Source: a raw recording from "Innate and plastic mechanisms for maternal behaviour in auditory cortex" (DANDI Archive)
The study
Virgin female mice can learn to retrieve isolated, calling pups while co-housed with a mother and litter. The authors imaged calcium in excitatory or inhibitory auditory cortex neurons during pure tones, pup calls and tempo-morphed calls, to ask how much call sensitivity is innate and how experience and oxytocin shape it.

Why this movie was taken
It is one of many recordings collected to measure sound responses in females with different pup experience; nobody chose it for what it shows, and it may be uneventful. Mouse EV23 (C57BL/6) is a pup-experienced, co-housed virgin; left auditory cortex, in vivo two-photon imaging. One grey panel shows a calcium indicator (type not recorded) in excitatory neurons; a cell brightens as calcium rises with firing. Pure tones were played, but their times and frequencies are not stored here. The clip covers 0 to 59.14 s, 232 frames about 0.26 s apart, from raw frames 833-1066 of 1450. A 3-frame running mean (0.8 s) blurs fast changes; light smoothing, fixed contrast, gamma 0.7. No motion or bleaching correction, so brightness can also change with movement or focus. Scale not recorded; orientation may be rotated or mirrored.

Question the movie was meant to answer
Do excitatory neurons in the auditory cortex of a pup-experienced female change their calcium signal during pure tones, and if so, which cells and when?

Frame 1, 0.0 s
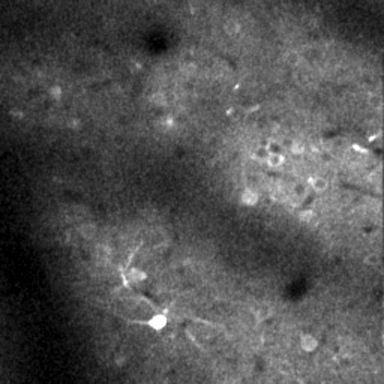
This is a patch of living auditory cortex, probably layer 2/3, where excitatory neurons receive sound-driven input from thalamus and neighbouring cells. When such a neuron fires, voltage-gated channels admit calcium, and the indicator brightens within a fraction of a second, then fades over about a second or more as calcium is cleared. In other mouse work, tones drive sparse, variable responses, with differently tuned neighbours intermixed. The experiment asks which cells tones recruit in a female that has lived with pups.

At the start, most identifiable somata are dim. Several are rings, with indicator in the cytoplasm around a dark nucleus, clustered in the brighter tissue beside a broad shadow, probably cast by a surface vessel. The diffuse glow between them is neuropil, the pooled signal of fine dendrites and axons. A few somata look filled, and one is saturated, with dendrites radiating from it. That cell may be highly active, but a single frame cannot separate firing from heavy indicator expression, and its clipped soma could hide further rises; its thinner dendrites would report them better. The short bright segments elsewhere are probably dendrites crossing the plane. This frame is therefore a baseline for resting calcium and expression, not evidence of a tone response.

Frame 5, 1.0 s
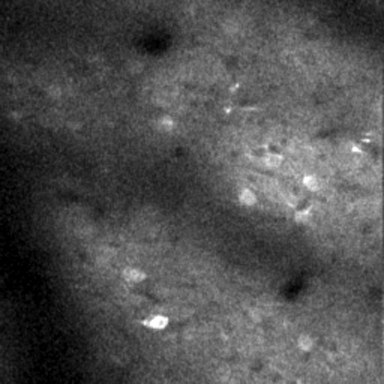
The cortex itself probably moved in this second, carrying a slightly different depth of tissue into the imaging plane, so most of the change is not neuronal firing. The strongly labelled neuron's dendrites fade from about 0.5 s and are nearly gone by 1.0 s. Calcium clearance could dim them, but it would not also reshape neighbouring ring-like somata, alter the dark vessel profiles and split nearby dendrite segments, which look doubled because the running mean blends positions. Posture shifts or licking commonly displace the brain in awake mice; the cause here is unknown.

One soma in the ring cluster brightens by 1.0 s where a small bright spot sat beside a ring. It could be firing, but the adjoining ring disappears simultaneously, so a new cell slice is likelier. The strongly labelled soma now shows a small dark centre, probably its nucleus. My suggestion that its dendrites would report firing better holds only while they stay in plane.

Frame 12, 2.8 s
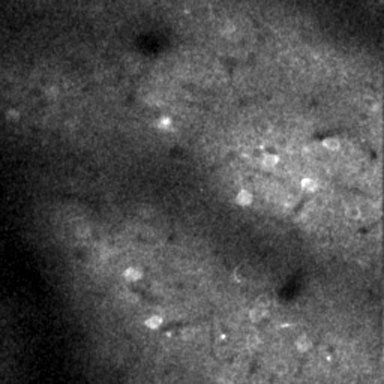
The cortex probably keeps shifting in depth, replacing cell slices, with one neuron giving an ambiguous hint of firing. Beside a small dark vessel profile, a ring-like soma absent at 1.5 s is bright by 2.0 s, strongest near 2.3 s, then dimmer at 2.8 s with its outline largely preserved. That rise and sub-second decline would suit a calcium transient. However, nearby dendrite segments vanish as it arrives, and other faint rings and small bright spots, probably neurites, emerge across the patch, so the cell may simply have passed through the plane.

The strongly labelled neuron also dims, losing its side process and clipped brightness by 2.8 s. Falling calcium is possible, but an off-centre slice would do the same. The soma that brightened by 1.0 s stays bright, favouring the new-slice explanation over one brief transient, though sustained firing remains possible. Without tone times, no change can be assigned to sound.

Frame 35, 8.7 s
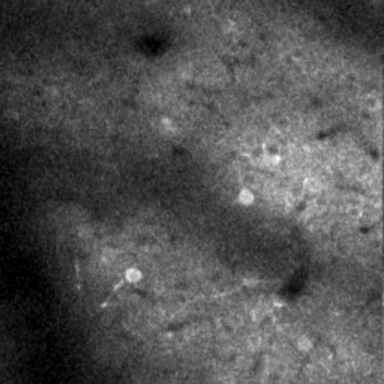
Two excitatory neurons probably clear calcium here, although the imaging plane is still settling in depth. The strongly labelled neuron of the opening frames, beside a narrow dark vessel in the lower tissue, thins from a filled body at 2.8 s to a ring by 3.8 s, holds as a ring to 5.1 s, and is nearly gone by 5.9 s. The vessel beside it, a bright spot and a fine capillary keep much the same pattern from 3.6 s, so this last fall fits calcium being pumped out better than a plane leaving the cell; the first thinning may mix both. The ring-cluster soma that brightened by 1.0 s also sinks to a faint ring by about 3.8 s as the surrounding vessels steady. The ring that brightened near 2.3 s fades by 3.8 s, as neurites and other somata around it go, so firing is not supported there.

Two somata flanking the vessel shadow stay bright throughout, suggesting heavy expression or sustained raised calcium rather than brief transients. By 8.7 s one of them gains a process, and a long thin dendrite and another neurite appear elsewhere. A dendritic calcium event is possible, but that soma does not clearly brighten alongside its process, so new in-plane segments are likelier. No tone response can be identified.

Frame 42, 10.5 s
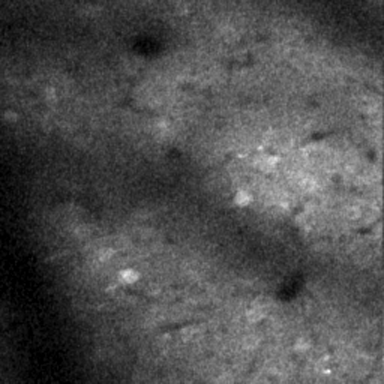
The cortex probably makes another abrupt shift in depth, then drifts sideways, so the neurites again report position more than firing. The two vessel-flanking somata and their surroundings are steady to 9.2 s. By 9.7 s the lower soma's process has almost gone, along with the long thin dendrite, the separate neurite and the bright patch by the large dark vessel profile. Calcium clearance could dim one dendrite this fast, but scattered, apparently unconnected processes vanishing together, with little immediate change in that soma, favours a plane shift. Two compact spots, probably neurites cut crosswise, appear far away at the same step.

A shorter stub of the process returns by 10.2 s without its soma brightening, as if the plane partly swept back. By 10.5 s both somata are dimmer and less crisp as vessels and cells shift together, so motion blur or off-centre slices explain this better than a shared fall in firing. No tone response is separable.

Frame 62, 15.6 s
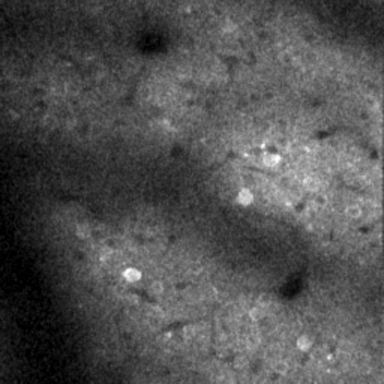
The cortex settles into a steadier position, and one brief event is the best candidate so far for dendritic calcium, though movement could still explain it. The two vessel-flanking somata regain crisp outlines by 11.3 s, supporting blur or off-centre slicing, not a shared fall in firing, at 10.5 s. The lower soma's stub is gone by 12.3 s with its body still bright.

Short neurite segments then appear in the far lower tissue at 12.3 s. By 13.1 s they are brighter, and a thin, beaded process lights up along the small vessel below that soma; all have faded by 13.8 s. Nearby vessels and somata barely shift, so calcium entering branches of one neuron is plausible. However, the upper soma and its surrounding neuropil dim slightly at 13.1 s, which fits a brief depth excursion.

Neither flanking soma flares with the processes, so their parent cell is unknown. By 15.6 s more rings are distinct, probably from better-centred slices.

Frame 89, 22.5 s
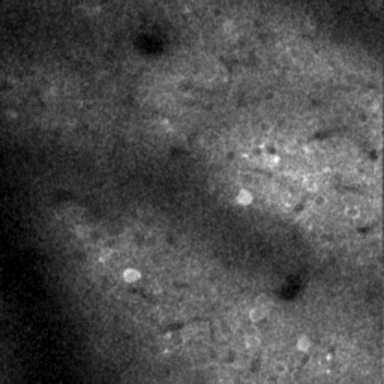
The cortex holds a nearly steady depth, interrupted by a brief excursion, and no soma shows a clear firing transient. At 18.9 s the cell beside the paired small vessels, the paired spots in the far lower tissue and the fine vessel edges all dim or blur together, then largely recover by 20.2 s. Neurons with unrelated tuning would be unlikely to fall silent together with the vessel outlines, so displacement explains this better.

The lower of those paired spots, probably a neurite cut crosswise, brightens at about 16.4 s and stays high for two seconds, to 18.4 s, while its partner stays visible and weakens slightly. Local calcium entry is possible, but its brightness is lost in the 18.9 s displacement and both spots later vary with plane position, so the rise is weak evidence.

The lower vessel-flanking soma softens from clipped to a dimmer body with a brighter rim, while two rings in the lower tissue become clearer by 22.5 s. A slightly different slice probably accounts for both, though a modest calcium decline in the soma cannot be excluded. Its persistent brightness still favours heavy expression or sustained calcium over a tone response.

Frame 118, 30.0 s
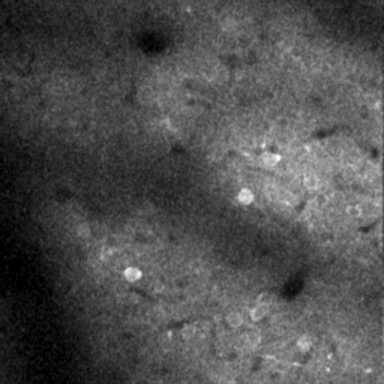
Two excitatory neurons probably fire in this interval, the clearer one giving the best candidate yet for a somatic transient. In the ring cluster beside the vessel shadow, the soma that was bright in the opening seconds keeps a faint ring through 25.3 s, brightens sharply around its dark nucleus from 25.6 to 26.1 s, then falls nearly to its earlier level by 27.4 s. Its outline and the vessels around it hold, which fits a short burst of spikes admitting calcium that is then cleared.

A small cell body between that cluster and the upper tissue follows: it appears at 27.6 s, peaks at 27.9 s with a hint of a process, and is gone by 28.7 s. Calcium entry is plausible, but the tissue softens near 28.2 s, so re-slicing remains possible.

The beaded process along the small vessel lights up again at 26.1 s, as at 13.1 s, and the upper vessel-flanking soma softens slightly both times. A repeated depth excursion now looks likelier, weakening my earlier dendritic-calcium reading. By 30.0 s, short neurite segments and another faint ring appear in the far lower tissue, probably a new slice. Without tone times, either somatic event may be sound-driven or spontaneous.

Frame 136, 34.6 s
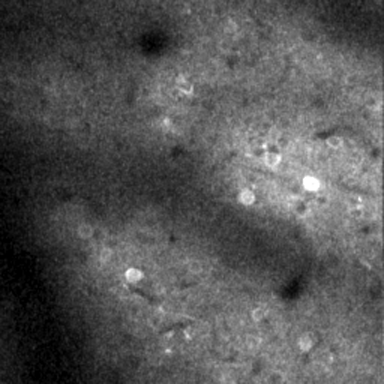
Two excitatory neurons probably fire in this interval, the second just before the cortex shifts in depth. The small cell body that appeared near 27.9 s shows faintly again at 31.0 s, then brightens much more strongly from 32.8 s, peaking at 33.3 s with a process tapering toward the cell beside the paired vessels. It fades from 33.5 s and is gone by 34.6 s. The branching vessel nearby looks much the same at 31.5, 33.0 and 33.8 s, so calcium entering soma and process together, then being cleared, fits well, though the slight blur at 32.3 s keeps a depth excursion possible.

The ring-cluster neuron that rose near 26.1 s fires again. Quiet at 33.8 s, it brightens as a ring around its dark nucleus at 34.0 to 34.3 s, while neighbouring vessels and the filled cell beside the paired vessels look almost unchanged. Only at 34.6 s does the plane clearly move: the soma is now filled and saturated, the paired-vessel cell turns ringed, and a new ring appears by the elongated vessel. Spiking probably began before the shift, which then exaggerates its size.

The far-lower neurites and corner structure, brightest by 31.5 s, fade by 33.0 s, probably with position. Nothing can be assigned to tones.

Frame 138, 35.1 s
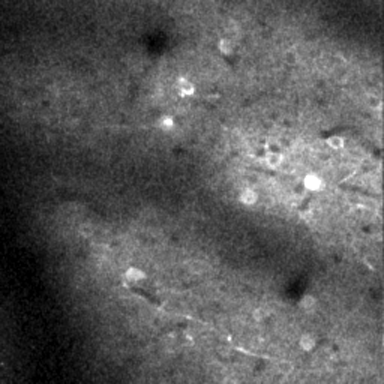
The cortex is still moving in depth, so most of these neurons change because a new slice of them is being sampled. Vessel geometry shows this: two separate dark profiles below the saturated soma become one elongated channel, while the lower vessel-flanking soma turns from round to cap-shaped and a new soma edge appears beside a small vessel in the upper tissue.

The beaded process along the small vessel returns, and by 34.8 s further segments appear beyond it, brightening by 35.1 s. They may be parts of one dendrite lying nearly in plane. Its third appearance alongside displacement further weakens a calcium-event reading.

The saturated ring-cluster soma stays clipped and loses its tiny dark centre. Continued firing is possible, but a slice missing the nucleus fits too. A compact body and the broken ring beside it brighten steadily over the half second, the former with a faint process. Calcium entry could do that, though the simultaneous plane change makes it weak evidence for firing, and no tone response can be assigned.

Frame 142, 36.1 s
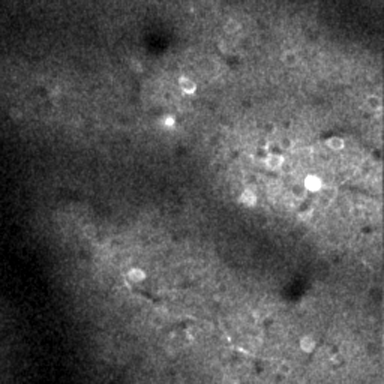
The cortex is probably still easing through depth, and most of these neurons are re-sliced more than they are firing. The broken ring beside the compact body closes by 35.6 s into a clear cytoplasmic ring around a dark nucleus. The compact body stays bright while its faint process fades, so their earlier brightening now looks more like slice position than calcium entry.

Around 35.8 s, a soma by the large dark vessel profile and another in the upper tissue nearly vanish. The lower vessel-flanking soma turns from cap to rounder body, and the beaded dendrite along the small vessel breaks up. Calcium clearance could dim the dendrite, but not reshape unrelated cells as well.

The saturated ring-cluster soma stays clipped as faint rings emerge around it. Because it was only a faint ring at 33.8 s and began to brighten before the plane moved, its persistence favours sustained high calcium over heavy expression alone, though clipping could hide a partial decline. No tone response is separable.

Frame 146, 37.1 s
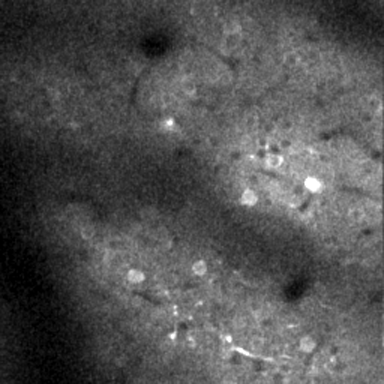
The cortex has probably moved to another depth, so one set of excitatory neurons leaves the imaging plane as another enters. The ring beside the compact body loses its outline from 36.4 s and is only a trace by 37.1 s, while the ring by the elongated vessel is gone by 36.6 s. Falling calcium could dim them, but a curved capillary profile also emerges in the upper tissue, favouring re-slicing.

Between the lower vessel-flanking soma and the vessel shadow, a soma is barely visible at 36.6 s, clear by 36.9 s and holds to 37.1 s. Beaded neurites appear below it in the same step, and a far-lower process, dim at 36.4 s, becomes bright and longer. A burst admitting calcium into that cell and its dendrites could look like this, but no continuous branch links them, so newly sampled tissue is likelier.

The saturated soma stays clipped, revealing nothing about its firing. No tone response is separable.

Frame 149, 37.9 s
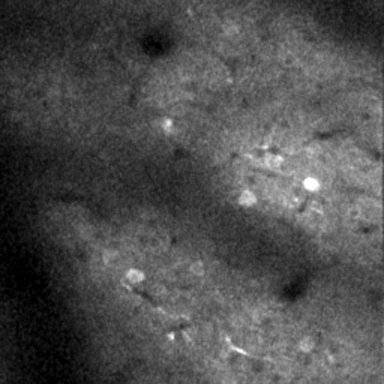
The cortex probably swings back toward the depth it held before 34 s, so neurons that had just entered the imaging plane leave it again, while one ring-cluster neuron stays loaded with calcium. After little change to 37.4 s, the soma between the lower vessel-flanking cell and the shadow dims to a thin ring by 37.6 s and is fainter by 37.9 s. Its roughly one-second appearance could pass for a calcium transient being cleared. However, the beaded neurites below it vanish in the same step, and the small vessel among them changes from a round to an elongated profile, so re-slicing is likelier.

The cell beside the paired vessels loses its crisp ring and looks filled again, as in the steady period. The beaded process along the other small vessel is back for a fourth time, and the lower flanking soma is again brighter along its rim. That repeated pairing suggests a dendrite lying at one particular depth rather than recurrent firing.

The saturated soma stays clipped although the surrounding cluster now resembles earlier frames in which it was only a faint ring, so raised calcium explains its brightness better than slice position. No tone response is separable.

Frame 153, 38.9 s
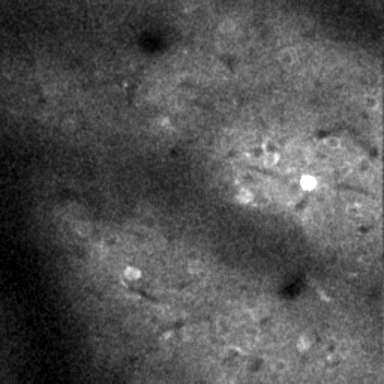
The cortex briefly revisits the depth of the steady period, then begins to slide away again, and one ring-cluster neuron keeps its calcium high throughout. At 38.4 s the vessels and cells around the saturated soma look much as they did in several frames between 7 and 14 s, when that soma was only a faint ring. Its present brightness is therefore probably sustained calcium from continued spiking, not a newly sampled bright cell.

By 38.4 s the small spots and short segment below the saturated soma are gone and the far-lower process has shrunk. The beaded dendrite along the small vessel strengthens until 38.4 s, then breaks up by 38.9 s. A ring beside the elongated vessel, probably the one lost by 36.6 s, emerges from 38.4 s as a thin capillary near the saturated soma sharpens. Indicator-free vessels changing along with neurons favours re-slicing for these.

The cell beside the paired vessels resolves from a blurred patch into a partial ring around a dark nucleus, again suggesting a different slice. The saturated soma widens between 38.4 and 38.9 s. A new burst could enlarge its clipped area, but no dendrites brighten with it, so a wider cross-section is likelier. No tone response is separable.

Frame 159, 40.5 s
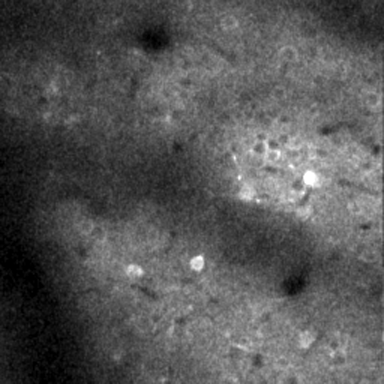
One excitatory neuron may fire at the end of this interval, just as the cortex makes another depth shift. The soma between the lower vessel-flanking cell and the shadow, probably the one that appeared near 36.9 s, holds as a faint ring from 39.2 to 40.2 s, then brightens strongly by 40.5 s with its outline and place almost unchanged. Spikes admitting calcium into a cell already in plane would do this, so my re-slicing explanation of its earlier appearance is now less secure.

Movement remains a serious rival. In the same step, bright beads, probably varicose neurites or dendrites cut crosswise, emerge at the shadow's edge in the ring cluster, dark nuclei and vessel profiles there sharpen, and the saturated soma contracts after growing angular from 39.4 s. Its smaller clipped area could mean falling calcium, but an off-centre slice fits the surrounding changes better. Whether the newly bright soma decays while staying in plane will help separate these. No tone can be assigned.

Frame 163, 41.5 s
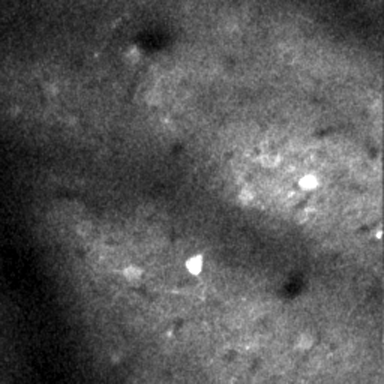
One excitatory neuron, the soma between the lower vessel-flanking cell and the shadow, still looks like a plausible firing candidate, but a depth shift now adds to its change. It fills from a bright ring to a clipped body between 40.5 and 41.0 s, while the nuclei and vessels in the ring cluster largely hold their pattern, so calcium entry from continued spiking fits this phase best. It has not decayed by 41.5 s, and clipping hides any further rise.

After 41.0 s the cortex moves: the ring-cluster beads and dark nuclei fade together, and the saturated soma turns two-lobed, then broad, probably from blended positions. The candidate becomes angular, with a thin process at its lower corner reaching toward fine neurites, suggesting a pyramidal cell sliced nearer its dendrite origins. Those neurites may therefore belong to it, weakening my earlier doubt about a link. Another bright body enters at the tissue edge and a soma emerges by the upper dark vessel profile, both probably re-sliced. No tone can be assigned.

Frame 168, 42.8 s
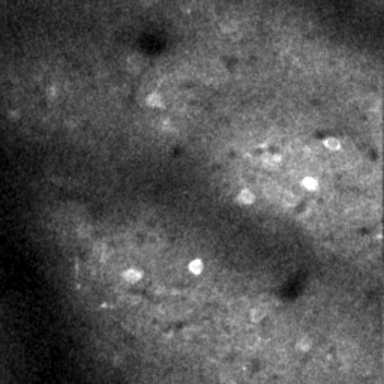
The cortex probably swings through depth again, and the soma between the lower vessel-flanking cell and the shadow stays bright through it, a modest point in favour of raised calcium. It shrinks from an angular, clipped body to a compact round one by 42.2 s and loses its corner process, then softens slightly inside by 42.8 s. A thin neurite running toward it from beside the small vessel outlasts the corner process, lingering to about 42.5 s, so the two need not belong to one cell. Beginning calcium clearance could explain the softening, but so could a slice farther from its dendrite origins. With no clean decay more than two seconds after it brightened, heavy expression is still possible.

Movement explains the wider exchange better. The ring by the elongated vessel is absent at 41.7 s, appears at 42.0 s and persists, probably the cell seen there earlier. The lower flanking soma passes from filled to ringed and back, the tissue-edge body fades, and the saturated soma contracts. An upper-tissue soma brightens from 41.7 s, but the soma by the upper dark vessel profile fades soon afterward, so firing is not established. No tone response is separable.

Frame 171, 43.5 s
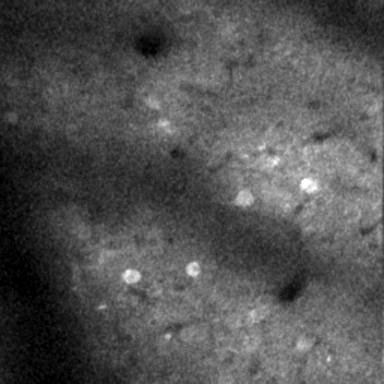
The soma between the lower vessel-flanking cell and the shadow now gives the decay its firing explanation needed, though the plane is moving again. Its clipped body dims stepwise from 42.8 to 43.5 s into a ring around a dark nucleus, keeping its place and round outline. As spiking slows and calcium is pumped out, cytoplasmic signal would fall below clipping and expose the nucleus, as here about three seconds after the cell brightened. That makes a transient somewhat more likely, but a slice closer to the nucleus would also turn it into a ring.

Depth movement is clear elsewhere: the ring by the elongated vessel is lost by 43.0 s while that vessel lengthens, and a thin capillary sharpens in the upper tissue. The lower flanking soma becomes rounder with a clearer rim, as the upper one loses its internal pattern. In the upper tissue one soma fades while its neighbour brightens, probably re-slicing. The saturated soma remains largely clipped, and no tone response is separable.

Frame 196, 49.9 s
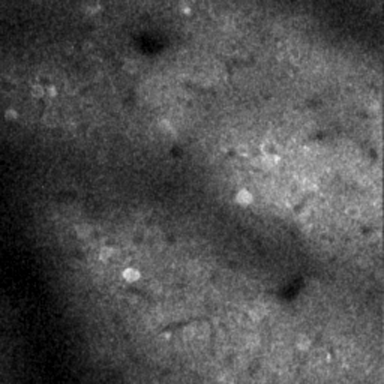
Three excitatory neurons show activity here that movement explains poorly. The soma between the lower vessel-flanking cell and the shadow dims progressively from 43.5 s, is a faint disc by 45.6 s and is lost in neuropil by 47.9 s. The saturated ring-cluster soma falls in parallel, leaving only a faint ring by 47.9 s, while both flanking somata stay bright. The cluster's vessels already match the steady period at 44.0 s, so spiking that slowed as pumps removed calcium fits better than a plane leaving the cells.

A third neuron fires as these fade. By 45.8 s a bright ring appears beside the narrow vessel of the lower tissue, in the place of the strongly labelled neuron of the opening seconds. It stays bright to 46.3 s and sinks back by 47.6 s, while that vessel, the spot beside it and the fine capillary hardly change. The plane settles just as it appears, so movement may sharpen its onset but not its decay.

Branched neurites near the lower flanking soma last only from about 44.5 to 45.3 s, during a displacement. A long thin dendrite crosses the ring-cluster tissue at 48.9 to 49.4 s amid steady vessels, so dendritic calcium is plausible there. Without tone times, no activity can be called sound-driven.

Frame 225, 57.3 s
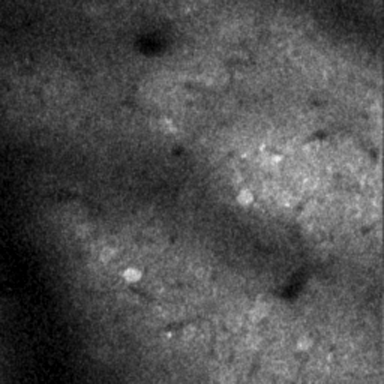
One ring-cluster neuron fires again, the clearest event of this interval. The soma whose calcium had drained by 47.9 s brightens from 50.2 s, peaks near 50.7 s as a ring around its dark nucleus, and falls to a faint ring by 51.7 s. The tissue is displaced at 49.9 to 50.2 s, which could colour the onset, but vessels and neighbours are steady from the peak through the decay, so a short burst followed by calcium clearance fits well. Its position is the same as in the earlier rises, near 26.1 s and from 34.0 s, and its dark nucleus shows it is not simply a filled, overloaded cell. It stays a weak ring through 53.8 s, is barely traceable at 54.8 s and returns only dimly at 56.1 s.

A curved process at the tissue edge appears by 51.7 s, is brightest at 52.0 to 52.5 s, weakens by 53.2 s, partly recovers near 54.0 s and is lost by 55.0 s. Dendritic calcium could do this, but it arrives as the tissue blurs, and no parent soma is visible, so the plane may simply have crossed it twice.

The rings across the shadow are lost by 52.5 s, probably re-sliced. At 57.3 s both flanking somata and the cluster's beads soften together, favouring displacement over shared silence. No tone response is separable.

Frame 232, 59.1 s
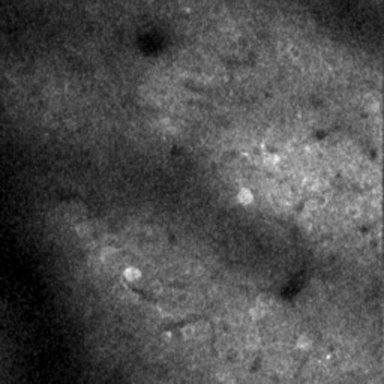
The cortex probably swings back to a depth it has visited before, bringing one set of neuronal slices into plane together. By 58.4 s the beaded process along the small vessel has returned, and by 58.6 s the lower flanking soma again shows a bright rim. This pairing, last seen near 37.9 s, supports a dendrite at a fixed depth, and the lower tissue's vessels now look most like those near 26.1 s, another moment when the process showed. The process begins just beneath that soma and may belong to it.

At the same step, dark nuclei or vessel profiles sharpen among the ring-cluster beads, rings emerge toward the tissue edge, and a compact far-lower spot appears. One central cluster neuron goes from a bright arc at 57.9 s to a ring at 58.4 s, then fades by 59.1 s while a nearby ring persists. A small calcium transient is possible, but its changing outline favours re-slicing.

Overall, the best evidence of activity is the ring-cluster neuron's repeated rises at nearly matched depth, near 26.1 s, from 34.0 s and near 50.7 s, joined by the parallel decline after 43.5 s; without tone times, no cell can be called sound-responsive.

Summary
Excitatory cortical neurons admit calcium when they spike and pump it out over about a second or longer. Heavy indicator expression can also make a cell bright, and here the cortex moved in depth, mainly before 3 s and from 34.6 to 43 s, so many cells changed because they were re-sliced. At 0.0 s one neuron with labelled dendrites was saturated; it dimmed to a ring and was nearly gone by 5.9 s, the last fall with steady vessels around it. From 11 to 34 s the tissue was steadier: two somata beside the vessel shadow stayed bright, one ring-cluster neuron rose from 25.6 to 26.1 s, and a small cell brightened at 27.9 s and more strongly at 33.3 s. The ring-cluster neuron began a longer bout at 34.0 s, just before the plane shifted, and stayed bright for about ten seconds. A soma between the shadow and the lower flanking cell brightened at 40.5 s. Both declined after 43.5 s and were faint or lost by 47.9 s, probably clearing calcium. The neuron of the opening seconds then lit up again at 45.8 to 46.6 s, and the ring-cluster neuron once more at 50.7 s.

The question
The movie answers this partly for activity and not at all for tones. Four neurons probably changed calcium: one ring-cluster neuron (near 26.1 s, from 34.0 to about 46 s, near 50.7 s, and perhaps from 1.0 to 4 s), the neuron bright at 0.0 s (falling by 5.9 s, again at 46 s), the small cell (27.9 and 33.3 s), and the soma beside the shadow (from 40.5 s). The ring-cluster neuron gives the best evidence, because at 38.4 s it is saturated among vessels and cells that closely resemble those of 7 to 14 s, when it was a faint ring. The second neuron's 46 s event is also strong, as its neighbouring vessel and capillary hold still while it fades. Depth movement, clipping and the running mean weaken the others more. Without tone times, firing could be sound-driven, spontaneous or movement-related, and one animal cannot show an effect of pup experience.

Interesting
1. Different neurons are bright at apparently similar depths. Nuclei and vessels in the ring cluster look alike at 0.0 and 36.1 s, yet the saturated neuron of 0.0 s is missing at 36.1 s and a cluster soma has become saturated. The first neuron's return at 46 s makes a real change of active cells likely. Matching each frame to a z-stack, or adding a calcium-insensitive red label, would test this.

2. The recurring process along the small vessel follows the path of a dendrite that, at 0.0 s, appears to run toward the saturated neuron. It may belong to that cell, not to the flanking soma I suggested. However, it shows near 12.8, 26.1, 35.3, 38.4 and 58.6 s, when that neuron's soma is dim, and not at 46 s, when the soma is bright, so its returns probably report depth. Confidence in its owner is low; tracing in a z-stack would settle it.

3. The ring-cluster neuron tends to brighten around small displacements: near 1.0 s, in the half second before the 34.6 s shift, and just after the blur at 49.9 s. Part of its activity may be linked to body movement or arousal. In other mice, brief whisker and body twitches, spontaneous or triggered by tones, accompany activity changes in a subset of auditory cortex neurons (PMC13326863). Confidence is low; tone times with face video and pupil size would separate sound from movement.

